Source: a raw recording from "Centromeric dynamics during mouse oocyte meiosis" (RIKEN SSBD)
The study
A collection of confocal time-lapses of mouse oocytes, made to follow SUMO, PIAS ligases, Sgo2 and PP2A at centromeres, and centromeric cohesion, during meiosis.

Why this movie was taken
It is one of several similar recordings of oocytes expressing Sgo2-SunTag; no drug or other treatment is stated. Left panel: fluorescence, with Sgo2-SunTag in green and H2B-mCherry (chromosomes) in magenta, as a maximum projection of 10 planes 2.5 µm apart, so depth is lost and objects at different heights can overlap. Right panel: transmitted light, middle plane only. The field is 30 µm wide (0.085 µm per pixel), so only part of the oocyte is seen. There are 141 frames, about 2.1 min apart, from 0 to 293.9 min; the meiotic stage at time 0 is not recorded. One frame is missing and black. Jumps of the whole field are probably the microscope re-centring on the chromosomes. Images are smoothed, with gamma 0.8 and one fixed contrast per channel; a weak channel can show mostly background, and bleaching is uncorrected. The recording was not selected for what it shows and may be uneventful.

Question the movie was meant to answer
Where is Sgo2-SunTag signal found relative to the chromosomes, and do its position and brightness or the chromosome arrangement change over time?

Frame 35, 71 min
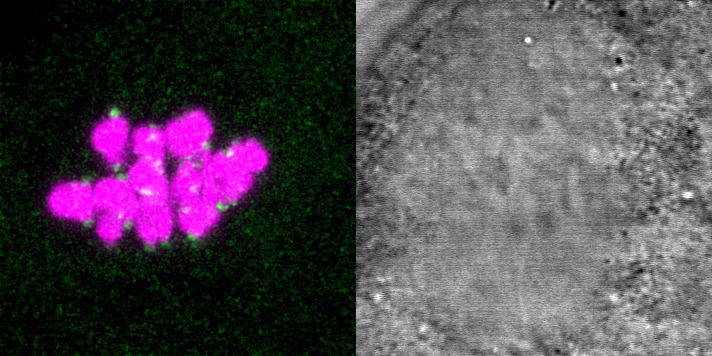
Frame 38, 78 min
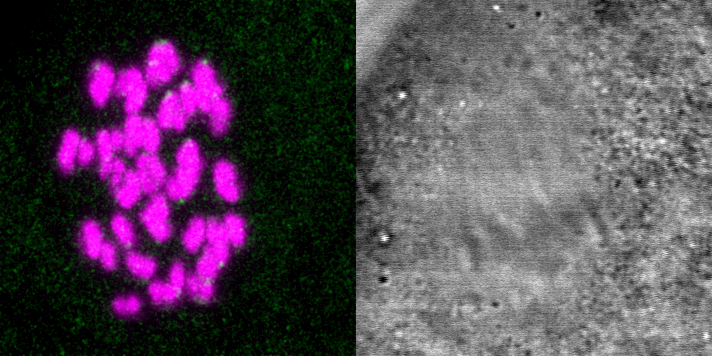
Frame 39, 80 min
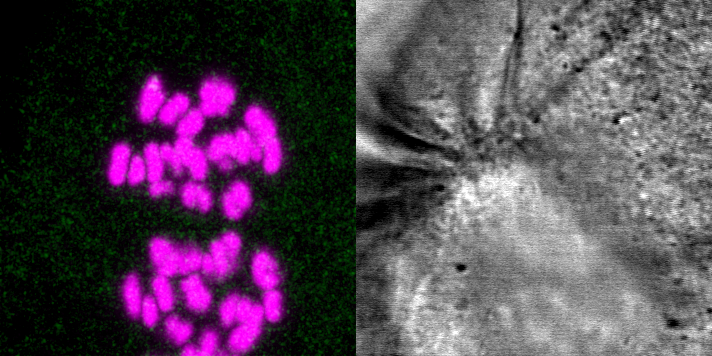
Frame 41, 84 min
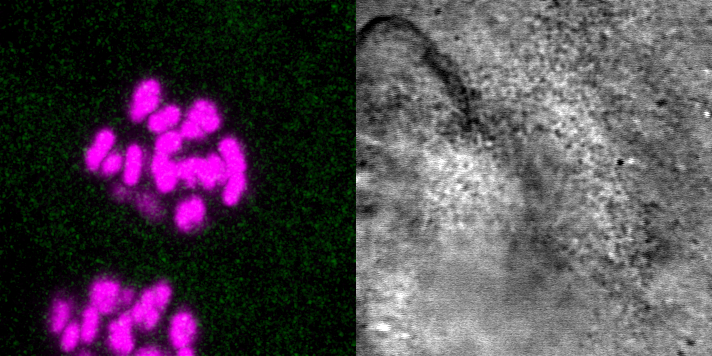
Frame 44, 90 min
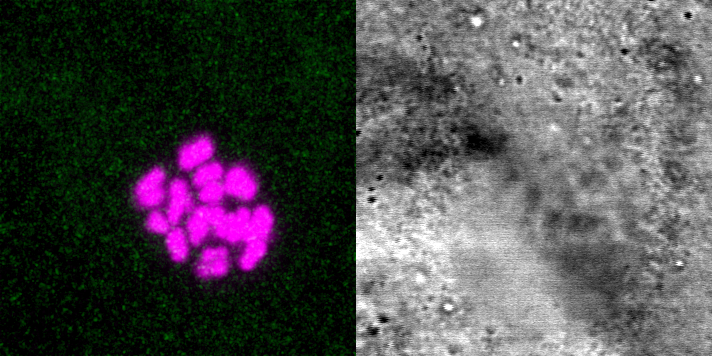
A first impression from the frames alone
The cortex folds deeply within one interval, only minutes after homologues part, and beside one set instead of between the two. Seen: the cortex is a smooth arc at 78 min. At 80 min several sharp folds converge on a point next to the upper set, and by 84 min a dark edge runs from the surface to that set. Homologues were still joined at 73 min, so this starts within about 4-7 min of separation. The anaphase axis runs obliquely along the visible cortex, not straight toward it. Inference: a local cortical contraction may begin very early and off-centre when the spindle lies oblique to the surface, and the axis later turns toward polar body extrusion. The radiating folds look like a membrane gathered toward one point. A jump in the imaged plane or a rolling oocyte could exaggerate the suddenness.

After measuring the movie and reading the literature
Egg's surface folds early during uneven division
In this mouse egg the surface folds sharply inward within about 4 to 6 minutes of the chromosomes separating; three sister eggs also change shape early, early one-sided folding is already published for slanted spindles, and whether the fold truly lies beside one chromosome set cannot be settled from a single optical plane.

The decisive test, a depth stack of the cortex, cannot be run here: transmitted light is one plane, while the chromosomes are a projection of ten. Whether the fold truly sits beside one chromosome set is therefore untested.

What is seen is an early division furrow. At the end of meiosis I the oocyte pinches off one set of homologues as a polar body. Here the surface is smooth at 77.7 min and deeply creased at 79.8 min, the creases meeting at one point. Coarse transmitted-light contrast, flat for six frames, jumps from 22.8 to 37.5. Homologues were joined at 73.5 and parting at 75.6 min, so the delay is 4-6 min. Some cortical deformation appears about as early in 4 of 4 oocytes, judged by eye and less abruptly in L18.

The offset is less general. The fold tip projects near the kept set in 2 of 4: the main movie (0.06, 0.15, -0.06 of the way to the other set) and L12 (0.12-0.23). In L11 it is midway; in L18 it lies toward the other set. Reading error and clipping do not remove the main-movie offset.

Projection could produce this. A ring midway along an axis tilted in depth, cut at the departing set's height, looks displaced toward the kept set. The two offset movies are those with shorter projected separation, and in main frames 39-40 the plane resolves only the departing set. Several measurements go against projection as the whole answer. The main movie's separation is 0.83-0.88 of L11 and L18, a tilt of only 28-34 degrees, which predicts a tip near 0.27-0.36. In frame 38 both sets are resolved and in 41 neither. L11 and L18 also resolve the departing set better at some frames without the offset. Plate shape does not separate main from L18. I therefore lower projection to about 60% and keep a real offset at about 25%. A change of imaged plane may add suddenness.

The biology is largely published. In meiosis I, spindles not perpendicular to the cortex furrow about 10 min earlier and only at the near surface (PMC6168559). Meiosis II eggs show a unilateral furrow before the spindle turns (PMC3179692). Off-centre furrows after Nampt depletion lie nearer the leading pole (PMC7341875). Obliquity as the cause of earliness is untested here, and L11, furrowing on two sides, is equally early.

The parent paper was not found. What remains new is only the unproven offset in 2 of 4 oocytes.

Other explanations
1. Ingression truly off-centre in 3D, beside the kept set: about 25%, alone or added to projection. For: 2 of 4 oocytes, offset larger than the estimated tilt predicts; unilateral off-centre furrows exist after Nampt depletion, though typically nearer the leading pole, the opposite side. Against: 2 of 4 oocytes lack it, both with longer projected distance; no depth data.
2. Change of plane or rolling reveals a fold already present: about 10% as main cause of the suddenness. For: recentring, fluorescence match falling to 0.73, transmitted-light visibility of the sets changing between 38, 39 and 41. Against: the cortex changes at a similar delay in the three other oocytes.
3. Blebbing or damage unrelated to cytokinesis: about 4%. For: rounded lobes beside the fold (main 40, L12 67-68). Against: division completes and a meiosis II chromosome arrangement forms in main.
4. Display or noise artefact: <1%.

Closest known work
NEAREST: PMC6168559 (opened), mouse meiosis I: with non-perpendicular spindles furrowing comes about 10 min earlier, in anaphase-1 (n=11), at the near cortex and not the distal one; midzone-to-cortex 7.1 against 23.8 um. Same: cell, stage, early one-sided ingression with an oblique axis. Differs: furrow attributed to the midzone-proximal membrane. Left as new: only the apparent offset toward the kept set, 2 of 4 movies, unproven in 3D.
PMC7341875 (opened): controls furrow bilaterally at the midzone; Nampt-depleted oocytes furrow unilaterally and off-centre, typically nearer the leading pole. Differs: depletion, opposite offset.
PMC3179692 (opened), meiosis II: unilateral midzone furrow first, then spindle rotation and bilateral furrows. Differs: activated eggs, meiosis II.
PMC8448345 (opened), anaphase II: RhoA-dependent ingression drives spindle rotation. Differs: meiosis II.

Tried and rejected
Centroid distance as a tilt measure: clipped by the field, replaced by edge-to-edge distance, which lowered the tilt estimate from about 40 to 28-34 degrees and weakened my projection reading. Transmitted-light visibility of each set as a depth cue: not specific, since L11 and L18 also favour the other set at some frames. Plate aspect (main 0.60, L18 0.60, L12 0.78, L11 0.41): does not separate main from L18. H2B brightness per set (main other set 159 against 220 in frame 42; L12 kept set 160 against 223 in frame 72): confounded by clipping and bleaching. Transmitted-light alignment 38-39: too weak (0.31) to test a change of plane. Early k-means centroids: unreliable while sets overlap.

